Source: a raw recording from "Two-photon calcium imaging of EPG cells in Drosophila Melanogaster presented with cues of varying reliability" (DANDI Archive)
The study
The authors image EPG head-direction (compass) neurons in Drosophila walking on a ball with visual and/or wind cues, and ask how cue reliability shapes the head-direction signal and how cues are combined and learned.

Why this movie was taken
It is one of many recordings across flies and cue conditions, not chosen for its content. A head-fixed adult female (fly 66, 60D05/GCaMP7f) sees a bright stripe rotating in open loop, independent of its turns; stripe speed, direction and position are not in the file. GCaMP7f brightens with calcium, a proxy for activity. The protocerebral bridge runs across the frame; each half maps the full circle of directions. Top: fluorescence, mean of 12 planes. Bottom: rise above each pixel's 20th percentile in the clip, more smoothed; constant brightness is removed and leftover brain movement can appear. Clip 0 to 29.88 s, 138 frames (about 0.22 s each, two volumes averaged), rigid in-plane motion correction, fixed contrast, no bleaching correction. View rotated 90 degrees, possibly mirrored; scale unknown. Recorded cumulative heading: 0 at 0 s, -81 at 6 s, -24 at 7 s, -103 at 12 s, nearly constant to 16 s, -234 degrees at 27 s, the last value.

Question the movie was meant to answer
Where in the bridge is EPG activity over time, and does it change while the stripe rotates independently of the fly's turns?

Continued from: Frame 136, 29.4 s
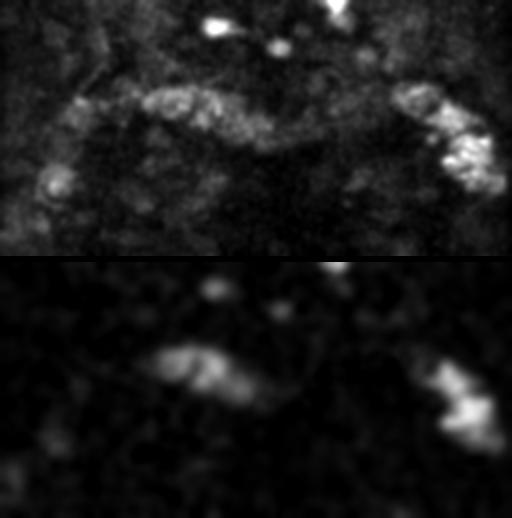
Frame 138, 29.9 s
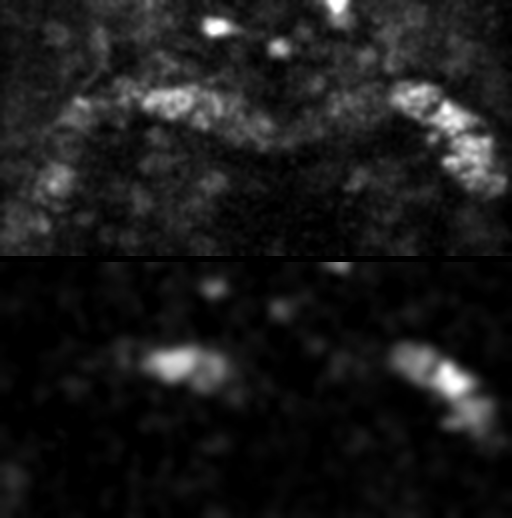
The EPG bump pauses, then steps further from the seam, continuing in the direction it has followed since 28.4 s. Through 29.7 s the second arm barely changes, while the first arm's inner flank begins to fade. By 29.9 s the second arm's next-inner glomerulus has become the peak, a further inner one has joined, and the outermost activity is nearly gone. The first arm's peak moves outward in step and its inner glomeruli dim, so the bump has rotated by about one glomerulus (nominally 45 degrees). Excitation of the leading edge and inhibition of the trailing edge probably drive this handover. The nearly steady cell bodies argue against focus drift.

Four consistent shifts modestly favour stripe drive here, though a sustained turn would look the same without heading. Across the clip, EPG activity clearly moves while the stripe rotates, but repeated reversals and holds do not suggest simple tracking of a steadily rotating stripe. Stripe position would be needed to separate visual drive, self-motion and drift.

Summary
EPG neurons hold the fly's heading as a calcium bump that appears once in each half of the bridge. From other work, recurrent excitation and broad inhibition sustain it, PEN neurons rotate it with turning (PMC5440168), and visual ring neurons tie it to landmarks.

Here a bump was usually present in both halves, with matched shifts. It moved toward the map's seam in the first second, split into two peaks by 1.7 s, and resolved to one by 2.4 s. It crossed the seam at 3.9–4.6 s, recrossed by 5.7 s and returned by 6.1 s. Repeated reversals of about one to two glomeruli followed until 10.0 s. After competing peaks around 12.4–13.1 s, a broad bump held beyond the seam from 13.7 to 15.0 s, then nearly collapsed by 15.7 s. It recovered by 17.7 s, flattened and moved about half the ring at 18.8–19.0 s, and re-formed at 19.4 s. Smaller swings filled 20.3–24.2 s. The bump relocated by about half the ring near 25.0 and 26.1 s, sat beside the seam until 28.4 s, then crossed and moved on until 29.9 s.

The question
The movie answers this partly. It shows clearly where EPG activity lies and that it changes during stripe rotation. The bump most often occupies the first arm's inner-to-middle glomeruli and the second arm's middle-to-outer ones (0.0, 7.2, 23.6 and 29.9 s), with visits beyond the seam (2.4–3.1, 13.7–15.0 and 27.3–28.4 s).

It does not show whether the stripe causes the movement. Reversals at 3.9–6.1 and 8.9–9.8 s argue against simple tracking of a steadily rotating stripe. Turning explains little: a closed-loop stripe-and-wind recording from another fly shows the bump following heading closely (r about -0.94), but here second-by-second steps match the sign of only 8 of 12 clear turns, and the weak correlation is within chance. Some swings do match (11–12 and 20–23 s). The bump also moves while heading is constant from 12 to 16 s, as it does in another fly watching an open-loop stripe without turning. Stripe position and finely sampled heading are missing, and the half-ring routes are ambiguous.

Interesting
1. Three times the bump relocated by about half the ring between successive frames (18.8–19.0, 24.9–25.1 and 26.0–26.2 s). Each time its peak was low beforehand while summed calcium was near or above its usual level, so the bump flattened rather than lost drive. A flattened bump may be easier to displace. I have moderate confidence in the pattern and low confidence in causation, because a fast sweep averaged within a frame would also look flat. Test with faster imaging, and ask across flies whether flatness precedes jumps.

2. Two directions are sometimes active together, in matching positions in both halves (1.7 and 12.4–13.1 s; less certainly 19.2 and 24.9 s). Conflicting cues may create rivals that inhibition has not yet resolved. I have moderate confidence, because calcium decay could mimic part of it, though not the rebound at 12.4 s. Test with faster imaging of the ellipsoid body, with and without the stripe.

3. Only around 15.3–16.4 s did activity fall everywhere, to less than half its usual level, and it recovered within about 1–2 s without bleaching or focus change. Recorded heading was constant then, so the fly may have been standing still. Confidence is low, with one case and no walking speed. Test against forward and rotational speed, which other work links to EPG bump amplitude (PMC9729112 for rotation).

